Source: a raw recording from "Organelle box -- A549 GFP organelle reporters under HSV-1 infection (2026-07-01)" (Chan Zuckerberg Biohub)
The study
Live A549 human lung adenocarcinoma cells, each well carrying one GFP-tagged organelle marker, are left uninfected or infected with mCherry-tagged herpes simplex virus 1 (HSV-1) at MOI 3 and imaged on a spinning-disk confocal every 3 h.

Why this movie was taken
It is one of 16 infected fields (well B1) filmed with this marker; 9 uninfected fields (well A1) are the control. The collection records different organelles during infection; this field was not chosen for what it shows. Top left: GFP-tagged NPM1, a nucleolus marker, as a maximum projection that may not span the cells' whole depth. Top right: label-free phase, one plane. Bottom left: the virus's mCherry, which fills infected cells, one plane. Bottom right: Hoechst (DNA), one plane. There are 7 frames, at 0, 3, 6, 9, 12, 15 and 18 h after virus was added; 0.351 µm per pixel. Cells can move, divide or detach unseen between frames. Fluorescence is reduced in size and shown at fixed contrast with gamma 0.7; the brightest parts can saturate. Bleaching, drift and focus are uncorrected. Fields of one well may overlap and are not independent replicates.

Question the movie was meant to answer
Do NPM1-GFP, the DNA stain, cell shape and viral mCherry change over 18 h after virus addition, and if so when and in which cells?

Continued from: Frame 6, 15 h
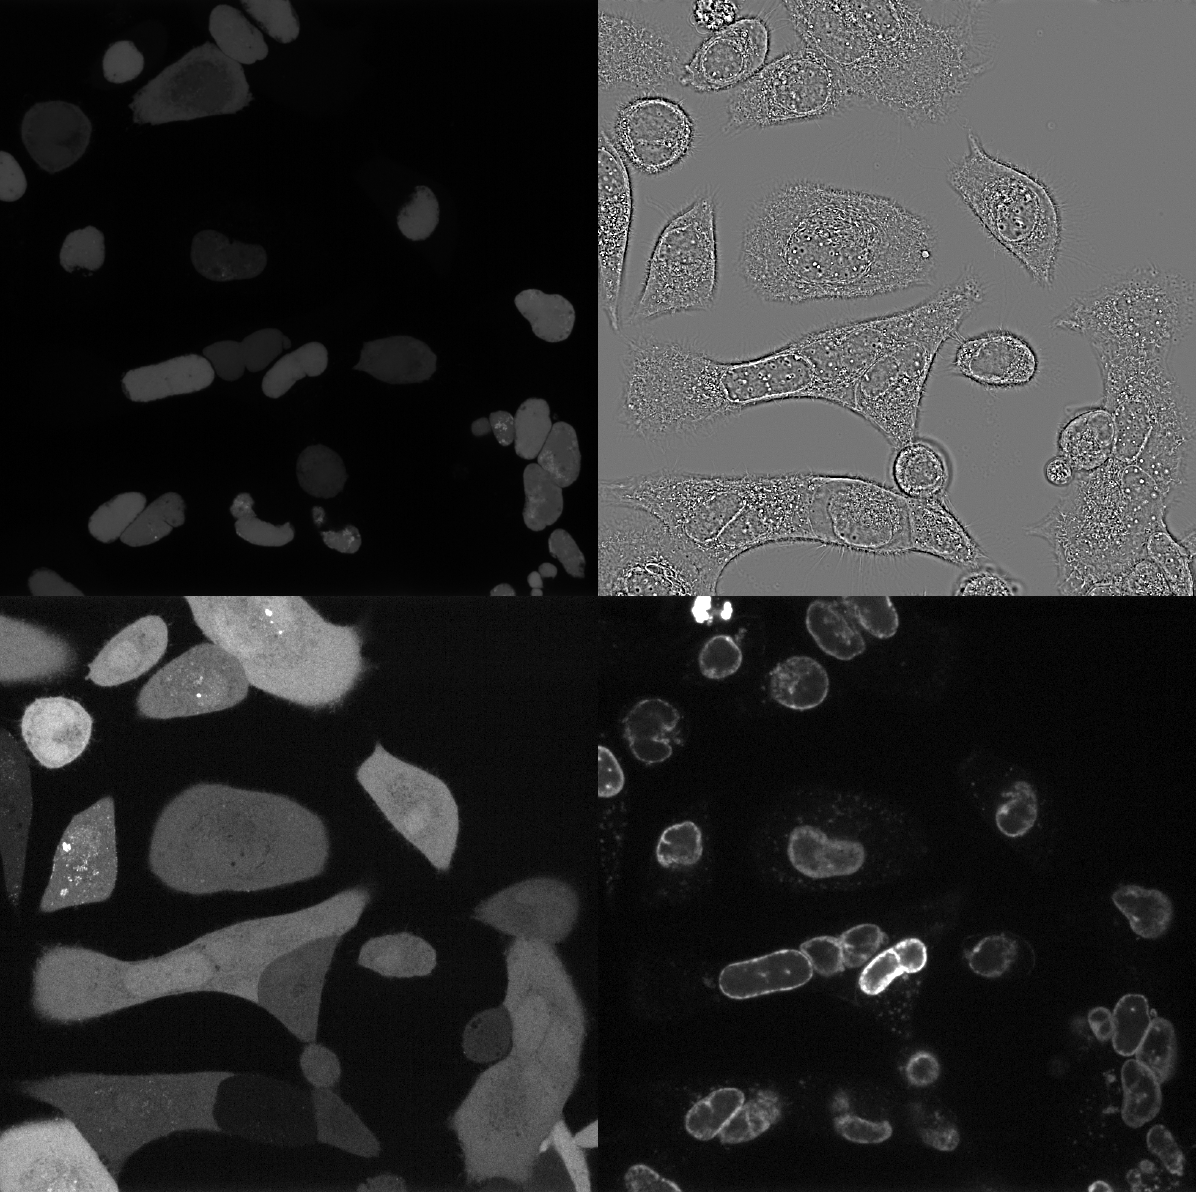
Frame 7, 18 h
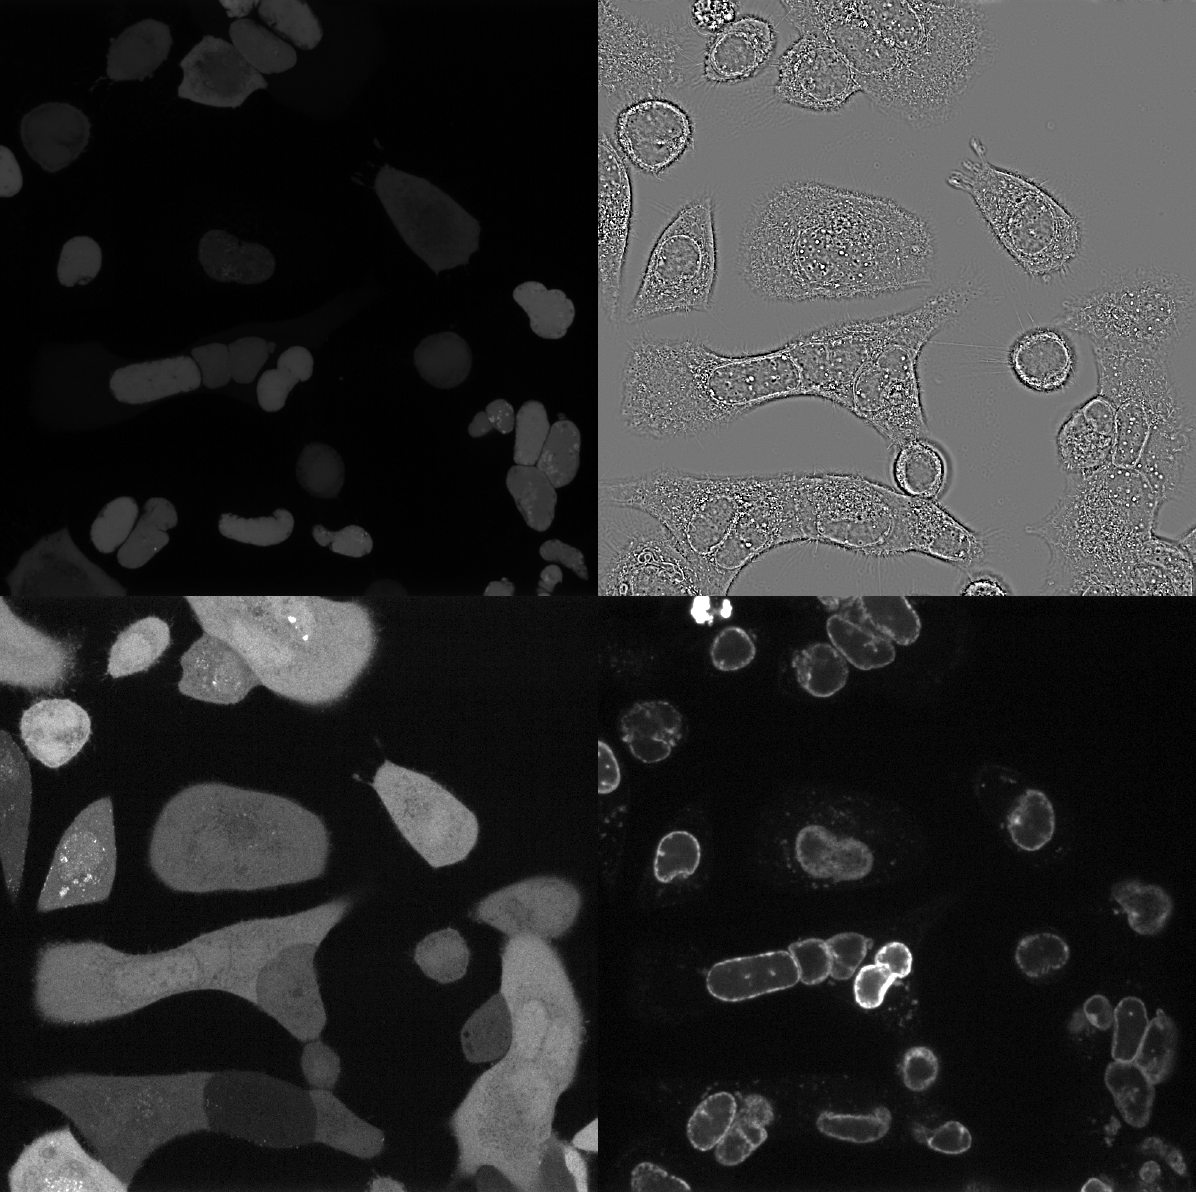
Loss of NPM1 from the nucleus is now the main late change, as chromatin remodelling nears completion in most cells. NPM1-GFP newly fills the bodies of three bright mCherry cells, at upper right, near the top and at lower left, and is faint around the nuclei of the long central cell. The upper-right and top cells had shown a faint cytoplasmic rise at 15 h; their nuclear NPM1 has now fallen to about the cytoplasmic level. Hoechst rims persist in both, and mCherry is retained. Selective nuclear leakiness or altered transport therefore fits better than cell lysis; in other work late HSV-1 infection impairs nuclear pores and then the envelope (PMC6584977). The equally bright large top cell still holds most NPM1 in its nuclei, so mCherry level does not set release time.

Reporter gain has levelled off in the brightest cells but continues in late ones, most clearly in the right-hand cluster. The low-mCherry elongated nucleus in the lower field now has nearly even NPM1 inside a Hoechst rim, while cluster nuclei keep some clumps.

Uninfected fields at 18 h keep bright nucleoli and filled chromatin, and their cells have spread to cover nearly all the ground, so this remodelling is not the effect of imaging or time in culture. A few uninfected cells around division also have cytoplasmic NPM1, but without Hoechst rims or widespread nucleolar loss.

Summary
HSV-1 uses the host nucleus for viral transcription and genome replication, and these A549 nuclei were reorganised as viral expression rose, on different schedules. At 0 h most nuclei held NPM1 in large nucleoli and Hoechst filled them. By 3 h NPM1 was partly dispersed and cells were contracting, with mCherry still at background. At 6 h mCherry became detectable in some cells, and several of their nuclei had chromatin pushed to the rim around hollow interiors, fitting viral replication compartments, although none was labelled. From 9 to 15 h mCherry spread to nearly every cell, NPM1 evened out and rims became common; the strongly Hoechst-stained cell followed late, losing its last NPM1 clumps by 15 h. Meanwhile some neighbouring cells apparently fused, so that several nuclei shared one evenly labelled body. From 12 h, and more often by 18 h, NPM1 filled some cell bodies while Hoechst rims often persisted, suggesting a leaky envelope or altered transport. In other work UL24 disperses NPM1 (PMC3019417) and late infection impairs the nuclear envelope (PMC6584977); neither was tested here.

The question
All four change. NPM1 dispersal and contraction begin at 3 h, before mCherry is detected; at 6 h mCherry and Hoechst rims appear in some of the same cells. At 9–15 h these changes spread, and NPM1 has entered two cell bodies at 12 h, four at 15 h and seven at 18 h. Order varies: some nuclei hollow while keeping NPM1 clumps, some lose nucleoli with little mCherry, and a few cluster nuclei keep clumps at 18 h. One cell fragments its DNA by 6 h. Another infected field of the well shows the same NPM1 decline. Three uninfected fields keep compact nucleoli and filled chromatin and spread towards confluence through 18 h, so light, Hoechst and time alone do not explain the changes. Total NPM1-GFP halves here while it rises in those fields, and their nuclei dim by only about 10–20%, so bleaching is at most a small part. The virus is the likely cause, but each condition is one well and an inoculum effect at 3 h is not excluded. Single-plane Hoechst and 3 h gaps are further limits.

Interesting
1. Cells appear to fuse during infection. Two cells separate at 3 h share one mCherry-filled body at 6 h; a lower-left pair with a border and unequal mCherry at 9 h is evenly labelled at 12 h. Nuclei in one such body still differ, one hollow while another keeps nucleoli, which may mean that each follows its own viral genomes. Joining is fairly sure and asynchrony clear, but overlap without fusion is not excluded. Test with a membrane marker, mixed differently labelled cells and ICP8 or viral DNA labelling.

2. NPM1 escapes while a Hoechst rim remains, in only some bright cells. A faint cytoplasmic rise can come one frame before, then nucleus and cytoplasm become nearly equal within 3 h. This suggests selective envelope failure or altered export. Escape is clear, the mechanism unknown. Test with an NLS-tagged reporter, lamin imaging, export inhibition and egress-deficient virus.

3. Contraction is partly reversible: the large central cell is rounded at 6–9 h and spread again by 15 h, as its mCherry rises. Cell cover falls by roughly a sixth between 3 and 6 h and partly recovers, while uninfected cells only spread. This may be a transient adhesion or cytoskeletal response to infection, or to the inoculum. Compare mock and UV-inactivated virus, imaging adhesions every few minutes.

